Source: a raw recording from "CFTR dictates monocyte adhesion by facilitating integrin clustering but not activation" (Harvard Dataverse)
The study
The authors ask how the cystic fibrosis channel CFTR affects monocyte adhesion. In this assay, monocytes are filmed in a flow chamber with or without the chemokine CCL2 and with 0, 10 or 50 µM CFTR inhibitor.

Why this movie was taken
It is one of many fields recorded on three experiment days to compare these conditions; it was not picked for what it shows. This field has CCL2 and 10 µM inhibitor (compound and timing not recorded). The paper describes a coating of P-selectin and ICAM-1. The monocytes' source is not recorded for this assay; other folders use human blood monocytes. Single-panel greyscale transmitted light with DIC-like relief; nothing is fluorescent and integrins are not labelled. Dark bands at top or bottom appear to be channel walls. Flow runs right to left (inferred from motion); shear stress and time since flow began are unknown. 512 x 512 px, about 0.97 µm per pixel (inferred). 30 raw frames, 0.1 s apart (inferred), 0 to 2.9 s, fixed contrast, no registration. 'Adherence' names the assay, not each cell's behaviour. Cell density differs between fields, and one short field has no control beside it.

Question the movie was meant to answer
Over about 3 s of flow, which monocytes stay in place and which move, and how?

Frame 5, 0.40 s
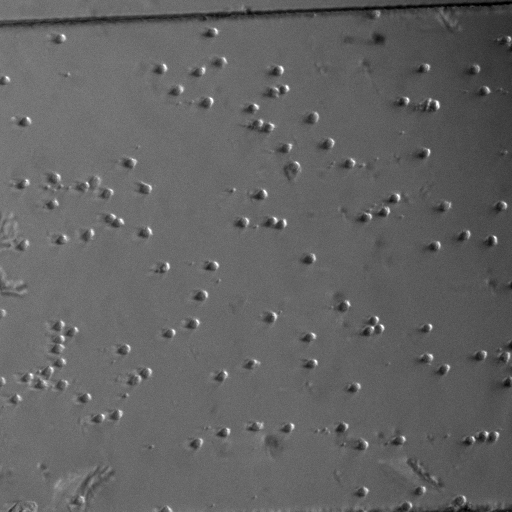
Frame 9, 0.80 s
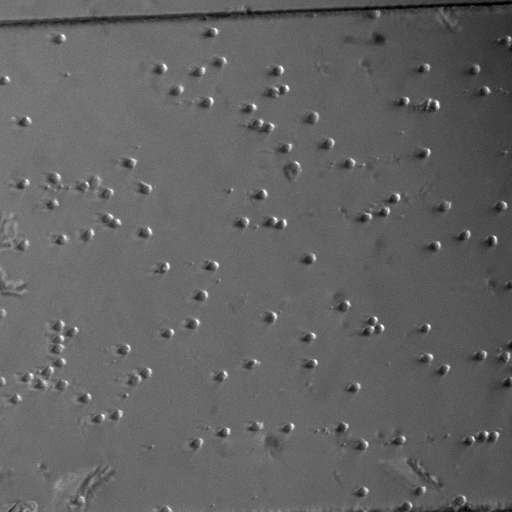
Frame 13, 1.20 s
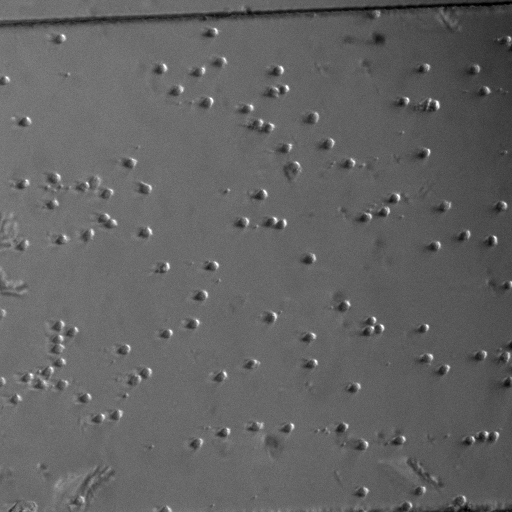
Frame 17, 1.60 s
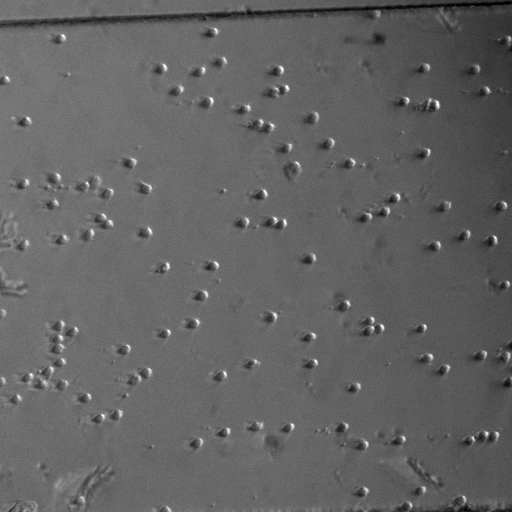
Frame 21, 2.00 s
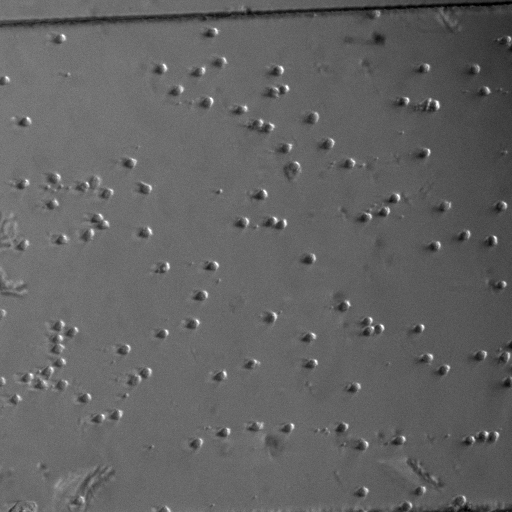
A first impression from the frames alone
Widely separated slippers and a small particle speed up and slow down together. Seen: the slippers and the particle quicken together around 1.1 s, are fastest near 2.2 s, slow sharply by about 2.5-2.6 s and pick up again, while most cells stay fixed. Established: turnover of a few selectin bonds makes each rolling cell fluctuate on its own. Inference: a common input, most simply pulsing flow, sets the pace. The two fast phases are about 1.1 s apart, which hints at pump pulsation, but two cycles cannot show a period. If so, speed traces here measure the fluid as much as the bonds, and slip counts could depend on the pulse phase sampled.

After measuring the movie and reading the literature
Slipping monocytes speed up and slow together
In this three-second film seven of the eight slipping objects tracked (six monocytes and a small particle) speed up and slow down together, most probably because the fluid pushing them is unsteady, although the flow itself was not measured.

The test that would decide the cause, a flow sensor or inert beads with frame timestamps, cannot be run on this film. What can be shown is the synchrony itself. Most monocytes are held; seven cells and one small particle slip at a few um/s. Seven of these eight objects, across the channel, speed up and slow down together: mean pairwise r = 0.80, against at most 0.40 for time-shifted traces, each peaking at zero lag. The eighth, touching another slipper, breaks step late. Held cells move by hundredths of a pixel, so stage jitter is excluded. All raw frames were used, without averaging or registration.

The same run's other two fields also show a shared time course, field 4 clearly (though 2 of 9 movers do not follow) and field 3 more weakly with five movers. Three fields of other conditions show none, with sensitivity to a quarter or half of this movie's modulation. Bonds turning over independently on each cell would look like those three fields, so here something common acts.

I judge that to be unsteady fluid drag, about 85% likely. In field 3 two drifting particles dip and surge with three of five slippers, r = 0.77 against 0.40 shifted, though one of the three follows poorly. In this movie and in field 4, loosely held cells lean downstream when slippers are fast and back when slow (mean p = 0.004 and 0.02), which uneven camera timing would not produce. That evidence is modest: 4 of 26 and 6 of 40 loose cells exceed r = 0.6, field 3 is not significant, the loose subset was chosen after a test on 102 held cells gave no mean lean, and the other conditions were not tested. Uneven frame timing therefore stays at about 12%.

The source of the unsteadiness is untested. A pump beat is not supported: fast phases are 1.0 s apart, but power is spread and each field has its own waveform. Slow, disturbed flow is possible: none of the run's three fields has streaking free cells, whereas all three others do, but washed-out cells would look the same.

The source paper could not be opened; the record is silent on flow steadiness. Unsteady syringe-pump flow is known (PMC7231304). What remains is a practical caution for these three fields: slip speed over 3 s probably reflects the flow of the moment as well as the bonds.

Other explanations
Irregular camera frame intervals (about 12%): files carry no timestamps, and this would scale all displacements, including field 3's particles, exactly as seen. Against: the lean and return of held cells, significant in 2 of 3 fields and carried by few cells; intervals would have to vary about six-fold and smoothly; no common mode in 3 of 3 fields of other conditions. Not excluded without timestamps.
Stage or focus jitter (<1%): held cells and image registration stay within hundredths of a pixel.
Independent bond turnover as main cause (<2%): predicts uncorrelated traces, as in the three other conditions, not here. It may explain the cells out of step (B; 2 of 9 in field 4), though B's contact with C is another reason.
Cell signalling that synchronises cells (<1%): the small particle follows the others at r = 0.94; its identity is unknown, so it may not be inert.
Periodic pump stroke with a 1.1-s beat (about 20%, a sub-form of the best explanation): fast phases are 1.0 s apart but power is spread and the sister fields have other waveforms.

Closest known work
Nearest opened: PMC7231304 (passages read): stepper vibration makes syringe-pump flow unsteady, especially at low rates. Same: unsteady drive of a small channel. Differs: no adhering cells. The drive used in the present study is unknown.
PMC9508572 (passages read): peristaltic pumps pulsate and need dampeners in cell-flow assays. Differs: endothelial cultures, no slip speeds in the passages read.
PMC10222968 (passages read): programmed pulsatile flow for organ chips. Differs as above.
PMC5663538, PMC10164934 (listed, not opened): P-selectin rolling and shear; between-cell synchrony not checked.
What is left as new: only that separate slipping monocytes in this run share a time course. Four searches (abstracts only) found no report of it as a readout of flow unsteadiness; that is a limited search.

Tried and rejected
First tracker returned no output and was rewritten. Free-cell streak length as a test of camera timing could not be done: the main movie has no streaks. Lean test on all held features, wall texture included: mean r 0.095, cross-stream -0.018. Lean test on 102 held cells: mean r -0.006, that is no overall lean; 10 cells above 0.5 against 0-8 for shifted traces, and 6 in the cross-stream control. Only after restricting to loose cells (sd > 0.03 px, chosen after these runs) and using phase-randomised traces was the mean significant. Field 4's faint particle did not follow the cells. No single pump period. No common mode in field 11 over all 180 frames. Not run: lean test in the other conditions.

